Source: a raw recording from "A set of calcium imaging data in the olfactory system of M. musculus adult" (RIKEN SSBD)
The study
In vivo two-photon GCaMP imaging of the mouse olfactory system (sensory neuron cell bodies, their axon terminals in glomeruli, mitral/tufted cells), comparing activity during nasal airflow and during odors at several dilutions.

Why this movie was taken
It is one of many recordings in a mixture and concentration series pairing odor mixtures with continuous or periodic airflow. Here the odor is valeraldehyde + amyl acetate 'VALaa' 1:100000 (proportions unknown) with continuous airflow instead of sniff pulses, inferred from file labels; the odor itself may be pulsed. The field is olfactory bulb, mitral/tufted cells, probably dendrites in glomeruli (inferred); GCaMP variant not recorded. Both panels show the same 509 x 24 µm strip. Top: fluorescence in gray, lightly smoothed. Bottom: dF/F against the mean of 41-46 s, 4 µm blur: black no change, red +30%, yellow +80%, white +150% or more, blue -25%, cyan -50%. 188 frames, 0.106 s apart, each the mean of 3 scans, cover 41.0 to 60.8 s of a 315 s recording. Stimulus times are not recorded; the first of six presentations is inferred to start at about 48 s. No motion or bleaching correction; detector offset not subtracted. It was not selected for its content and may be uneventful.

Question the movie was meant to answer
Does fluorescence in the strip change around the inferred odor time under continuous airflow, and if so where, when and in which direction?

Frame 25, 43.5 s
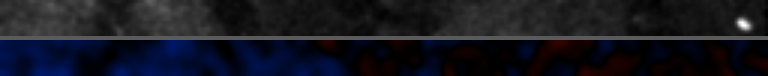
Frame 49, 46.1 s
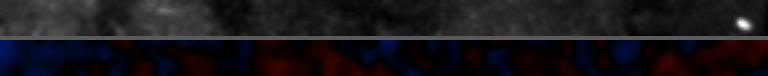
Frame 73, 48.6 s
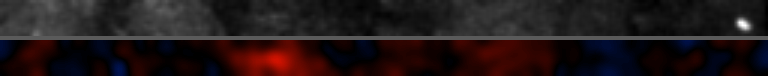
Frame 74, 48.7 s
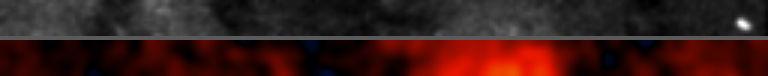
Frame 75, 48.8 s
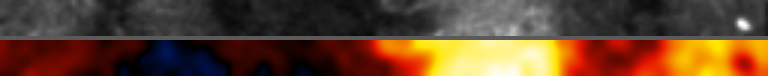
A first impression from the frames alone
The gap between the two odor-driven tufts may be a separate glomerular territory with its own activity. Seen: at rest the faint mid-strip patch extends past the sharp edge of the odor-driven part, up to the dark band before the cell-body tuft. The supposed gap is therefore labelled about as brightly as the mid-strip tuft itself. It rises only to about +40% while its neighbours exceed +100%. It returns to baseline by 50.3 s, while both neighbours are still near +26%, then sits at about -3 to -6% with sharp borders at 50.7-51.7 s. Weak local rises occur in or partly over this place outside the response, at about 41.5, 53.9, 58.9 and 60.1 s. Known: scattered or out-of-focus light cannot decay before its source. Inference: a separate small tuft, weakly driven or contaminated by scatter, and possibly suppressed after odor. The notes call this tissue inter-tuft and do not link its separate rises. A dip of similar depth at 47.4-47.9 s keeps suppression unproven.

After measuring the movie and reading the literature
A dim gap is probably its own glomerulus
A dim strip about 42 µm wide, lying between two patches of mouse olfactory bulb that respond strongly to odor, fluctuates as a separate unit in all four recordings of one field, so it is probably a small neighbouring glomerulus, while its supposed dimming after the odor is not established.

Tests that could not be run come first: no z-stack, no full 315 s recording, no other five presentations, no second animal. All four movies view one field, so counts below are repeats and not replicates.

Mitral and tufted cells each send one apical tuft into one glomerulus, so calcium signals here should form blocks with sharp borders (established knowledge). Is the dim strip between the mid-strip tuft and the cell-body tuft empty tissue lit by its neighbours, or such a block?

It behaves as a block in 4 of 4 movies. At rest it has about 70% of the mid tuft's brightness. In quiet frames, with neighbours at several lags, motion and any sniff rhythm removed, its two halves still correlate at 0.57-0.66 and its upper and lower rows at 0.57-0.69. Three dark strips reach at most 0.27, windows inside the mid tuft at most 0.42, and a known separate tuft 0.89-0.95. It forms its own cluster in 167-199 of 200 resamples, with borders about 42 µm apart.

Artificial sniffs without odor give the best evidence. In 2 of 2 periodic movies the strip's modulation, in absolute light, equals or exceeds both neighbours', while the dark band beyond it has almost none. Spill cannot do that. In movie 42 it leads the mid tuft in 22 of 22 cycles, by 33 ms. In movie 44 it does not (5 of 22), and clustering with the rhythm left in does not split it there. A sub-domain of the mid tuft therefore keeps about 12%.

The odor rise is a different matter. It is small, lowest inside the strip, no larger in absolute light than in the dark band, and fitted by the neighbours with R2 0.84-0.95. Spill probably supplies most of it. The reader's point that scatter cannot outlast or precede its source is sound, but the mismatch is only about 0.04.

The post-odor dip is not established. The strip is no lower than in 40% of quiet windows; it drifts lower later, and no companion shows a clear dip. It is, however, low against pre-odor windows in movies 43 and 41, so a faint suppression is not excluded. The four named rises are real but are 4 of 10.

Averaging three scans, blur and the 20 s excerpt cannot create the block, since identically processed control strips lack it; the excerpt does limit the dip test. I put a separate territory at about 85%; that it is a glomerulus, and why it fluctuates, is inferred. Sniff-locked glomeruli are well documented (PMC7378796). What remains is one more example, and a warning not to use this strip as background. The probable source, Iwata et al. 2017, could not be opened.

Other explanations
(a) Inter-tuft tissue showing only scattered or out-of-focus light: about 3% for resting and sniff signals; about 65% as the main source of the odor rise (spatial minimum inside the gap), though the fit leaves +0.03 at +0.96 s and -0.04 at +1.28 s in movie 43. (b) Sub-domain of the mid-tuft glomerulus or different cells within it: about 12%; movie 44's shared phase and raw clustering allow it; movies 41-43 argue against. (c) Not a glomerulus in this plane but a separate structure (lateral dendrites, periglomerular neuropil, glomerulus above or below): about 7%; cannot be tested without a z-stack. (d) Motion: gap against vertical cell-body position r -0.38 (43) and -0.28 (41), but coherence remains after regression; about 2%. (e) Blur or averaging sharing noise: dark strips and in-tuft windows treated identically do not show it. (f) True post-odor suppression: about 7%; not above drift, but low against pre-odor windows in 43 and 41 (13% and 6%), so not fully excluded.

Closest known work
Nearest opened: PMC7378796 (passages), two-photon GCaMP6f; 90.2% of OSN-terminal glomeruli in anesthetized and 64.6% in awake mice lock to sniffing by inhalation-triggered average. Same: sniff-locked glomeruli with individual timing. Differs: OSN axons, natural breathing, ROIs drawn on mean images. PMC13116878 (passages): glomerulus-specific basal activity; states, citing Iwata 2017, that about half of glomeruli (axons) and 80% (mitral dendrites) respond to airflow. Differs: ratiometric slow map in awake mice. PMC11908152 (passages): excited and suppressed M/T glomeruli; differs: concentration series, and suppression is not established here. PMC3578271, PMC6397951 (abstracts only): juxtaglomerular cells tied to single glomeruli. What is left as new: only the location of one more such unit in this field.

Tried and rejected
Post-odor suppression: not above drift in 43, no clear dip in 0 of 3 companions. Scatter for the resting signal: rejected with three dark-strip and three in-tuft negative controls and one positive control in 4 movies. My first coherence values (0.71-0.78) came from blurred dF/F with close windows and are inflated by shared blur; the wider gray-panel values (0.57-0.69) replace them. The residual share in the first test (85%, movie 43) falls to 79% with lagged neighbours; in the periodic movies most gap variance is the sniff rhythm, and 22-26% of SD remains after removal. dF/F from the linearised gray panel inflates the response (1.13 instead of 0.31) through the display's black level, so dF/F was decoded from the colour panel. Average-linkage clustering without rhythm removal does not isolate the gap in 44 up to k=8 and joins it to the far-left tufts in 42; in 43 it needs k=7. Two early runs failed on an out-of-range window and were redone.

